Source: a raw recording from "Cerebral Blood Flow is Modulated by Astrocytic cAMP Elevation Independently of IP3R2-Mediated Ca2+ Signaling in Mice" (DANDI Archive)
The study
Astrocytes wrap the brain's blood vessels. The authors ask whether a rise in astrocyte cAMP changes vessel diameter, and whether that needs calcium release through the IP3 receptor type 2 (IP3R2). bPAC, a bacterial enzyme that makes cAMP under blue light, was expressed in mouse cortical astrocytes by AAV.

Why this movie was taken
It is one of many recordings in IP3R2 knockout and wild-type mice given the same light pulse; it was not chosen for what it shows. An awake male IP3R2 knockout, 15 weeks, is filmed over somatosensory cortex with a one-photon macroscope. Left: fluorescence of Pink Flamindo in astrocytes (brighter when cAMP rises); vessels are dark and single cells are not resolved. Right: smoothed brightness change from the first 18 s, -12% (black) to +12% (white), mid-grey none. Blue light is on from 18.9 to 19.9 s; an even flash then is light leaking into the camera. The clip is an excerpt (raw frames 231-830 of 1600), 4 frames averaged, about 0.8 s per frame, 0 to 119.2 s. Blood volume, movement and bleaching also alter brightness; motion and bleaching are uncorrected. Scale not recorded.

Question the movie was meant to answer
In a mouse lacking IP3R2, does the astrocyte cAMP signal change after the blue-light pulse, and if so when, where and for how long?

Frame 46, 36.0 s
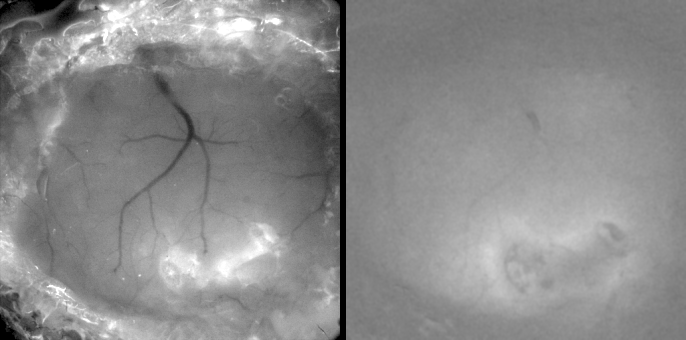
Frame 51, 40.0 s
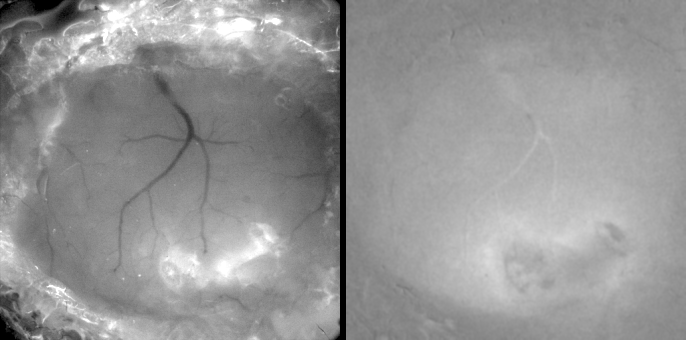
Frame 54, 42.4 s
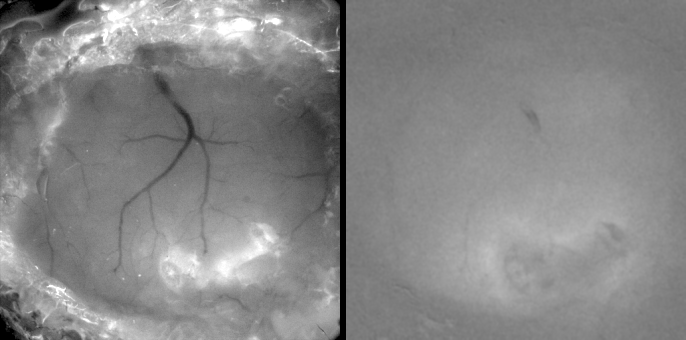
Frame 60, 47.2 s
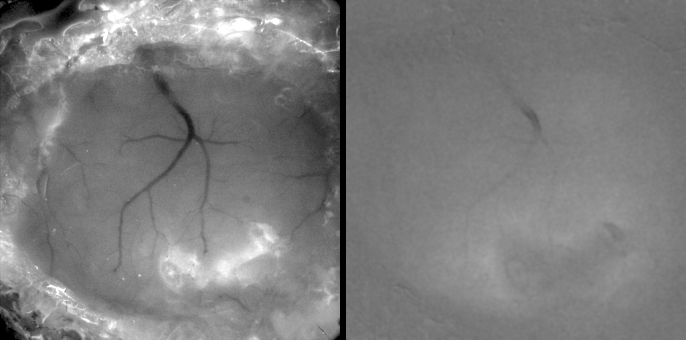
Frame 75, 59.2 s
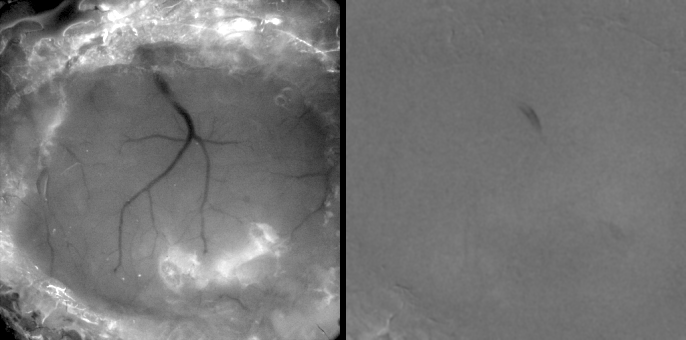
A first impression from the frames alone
One trunk segment dilates alone for about half a minute, starting about 15 s after the pulse and peaking as the astrocyte signal ends. Seen: a dark sliver appears only at the bend by 36.0 s. It persists through 42.4, 47.2, 54.4 and 60.8 s and is faint by 68.0 s. The notes measured up to about 17% widening at 60 to 63 s, while the trunk above and the branches below kept their width. At 57.6, 64.0 and 68.0 s the sliver appears partly split into parallel streaks, which suits two walls moving outward better than a one-sided shift. Known: vessel tone can vary along a vessel, and blue light alone has been reported to dilate cortical arterioles in naive mice. Inference: the segment may have a distinct wall or endfoot supply, may relax late after astrocyte cAMP, or may be drifting spontaneously. This animal's other recording reportedly showed a second dilation without a pulse, so chance timing is possible. A change confined to one segment is the unexplained part.

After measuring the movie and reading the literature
One short vessel stretch swells after light pulse
In one knockout mouse out of five mice looked at, the same short stretch of a brain-surface vessel widened by about a fifth, starting about 15 seconds after the light pulse in both of its recordings, while the vessel above and the branches below changed far less; whether the light caused it is untested.

The cause is untested: no sham-pulse, no-pulse or bPAC-free movie exists here, vessel type is unlabelled, and movement was not recorded. What is seen is one mouse's vessel.

In this knockout most of the visible vessel tree keeps its calibre after the light pulse. Where the trunk bends above its fork, the vessel first narrows by up to 9%, then widens from about 35 to 74 s, reaching +19% at 62 s, and returns close to baseline. Both walls move outward by about half a pixel. At the peak, trunk above and branches below differ from baseline by about 1% or less, but the stretch next to the fork widens by 5%, so the effect tapers rather than stopping. Image shifts are negligible. Blur in the upper trunk could hide a dilation, but the bend blurred equally would still gain 24-27% in absorbance; 1-4% is seen. The observation is confirmed, apart from 'alone'.

The same stretch widens in the animal's other recording, starting at 34 s and peaking at +26% at 68 s. So it occurs in 2 of 2 recordings of this mouse, and in 0 of 4 other mice by a contrast test that would miss widenings below about 10%. The close onsets favour a link to the pulse. Against it, the same stretch widens 18% with no pulse at 115 s in the second recording, rises slightly at 117-118 s in the main one, and the 19 s baselines are not flat. The correlation between recordings is 0.68 overall; 0.89 holds only for a window chosen afterwards. The excerpt hides the rest of each recording. I put pulse-triggering at even odds.

The vessel may be a vein: in the main movie, brief brightenings reduce branch absorbance at almost constant width. In the other recording branch widths move by 3-5%, which weakens this. The bend follows the tree's fast fluctuations with 1.4-2.6 times the amplitude, but most of its slow swelling is its own. I infer a compliant or tone-bearing stretch; this is untested.

The nearest opened paper (PMC11931294) reports fast constriction of large draining veins at locomotion onset in awake mice. Left as new is the slow widening of one stretch, in one mouse. Blue light alone dilates naive arterioles but not veins, so it is a rival if this stretch is arterial. Venous mural cells can change flow when driven optogenetically, which makes active tone conceivable only. The source paper could not be opened; its title already makes vessel change after astrocyte cAMP without IP3R2 the general result.

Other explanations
1. Spontaneous slow fluctuation of a labile stretch. For: +18% with no pulse at 115 s in rec_16130274, a small no-pulse rise at 117-118 s in the main movie, a non-flat 19 s baseline, no such patch in 4 other mice given the same light. Against: 3 SD crossings only 1.6 s apart in the two recordings (n=2). Probability 0.45. 
2. Refilling after arousal: draining veins shrink at locomotion onset (PMC11931294). For: bend narrows at 20-27 s (main) and at 16 s, before the pulse (rec_16130274). Against: overshoots by about 20% for 30-60 s; movement not recorded. Probability 0.3, overlapping with 1 and the best explanation. 
3. Direct blue-light dilation of smooth muscle (PMC5290324). For: shown in naive arterioles. Against: veins did not respond there, and 0 of 4 other mice show it. Not excluded if this stretch is arterial. Probability 0.15. 
4. Whole-trunk dilation hidden upstream by blur. Against: blurred-bend control predicts +24% depth, +27% area; at most +4% seen in the main movie, and -0.5 to +4.6% in rec_16130274, where baseline scatter is 3-5%. Probability 0.05. 
5. A second vessel lying over or under the bend dilates. Against: averaged zooms show one vessel with two moving walls; widefield cannot exclude it. Probability 0.07. 
6. Focus, tilt or motion. Against: shifts at most 0.12 px, both edges move, neighbours do not, repeats. Probability 0.03.

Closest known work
Nearest opened: PMC11931294 (passages), Eyre et al. 2025: awake mice, thinned window; the large draining vein shows a fast blood-volume decrease and constriction with bright borders at locomotion onset. Same: a large surface vessel near the window edge behaves differently from its neighbours, and a brief narrowing is seen here. Left as new: a 30-60 s widening of one stretch while the rest of the same vessel changes little, after an astrocyte cAMP pulse, in one mouse. 
PMC4181491 (opened): Gao and Drew abstract; dural vessels mostly constrict during locomotion, pial arteries dilate 19.7%, veins 6.6% and more slowly. Differs: no single stretch within a vessel. 
PMC5290324 (passages): blue light dilates surface arterioles of naive mice, veins unaffected. A rival cause; no single-stretch restriction in the passages read. 
PMC10487464 (passages): macroscope through thinned skull, astrocyte Opto-alpha1 mice; spontaneous arteriole fluctuations, no light-driven change beyond controls. 
PMC10771846 (passages): optogenetic actuation of SMA-negative mural cells changes blood flow; no diameter of one vein stretch. 
PMC9780254 (passages): astrocytes amplify late penetrating-arteriole dilation; not conducted to the surface. 
PMC6971292 (abstract only): precapillary sphincters control a short stretch, at a different vessel level.

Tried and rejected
Motion or focus. Clipping to black. Sensor brightening as the source of apparent darkening. Hidden upstream dilation (blur control). First injection control by stretching profiles: width recovered, area not valid in the blurred trunk, replaced. Simple passive scaling of whole-tree changes: fast part fits, slow part does not. 
Could the processing have made it? Averaging 4 frames to 0.8 s and resizing 512 to 340 px cannot create a 40 s widening at one place in two recordings. The percent-change panel was not used for widths. Gamma and 8-bit scaling were undone. Widefield imaging sums over depth, so an overlying vessel remains possible. The excerpt is a real limit: it keeps raw frames 231-830 of 1600, so earlier or later spontaneous widenings cannot be seen or counted.

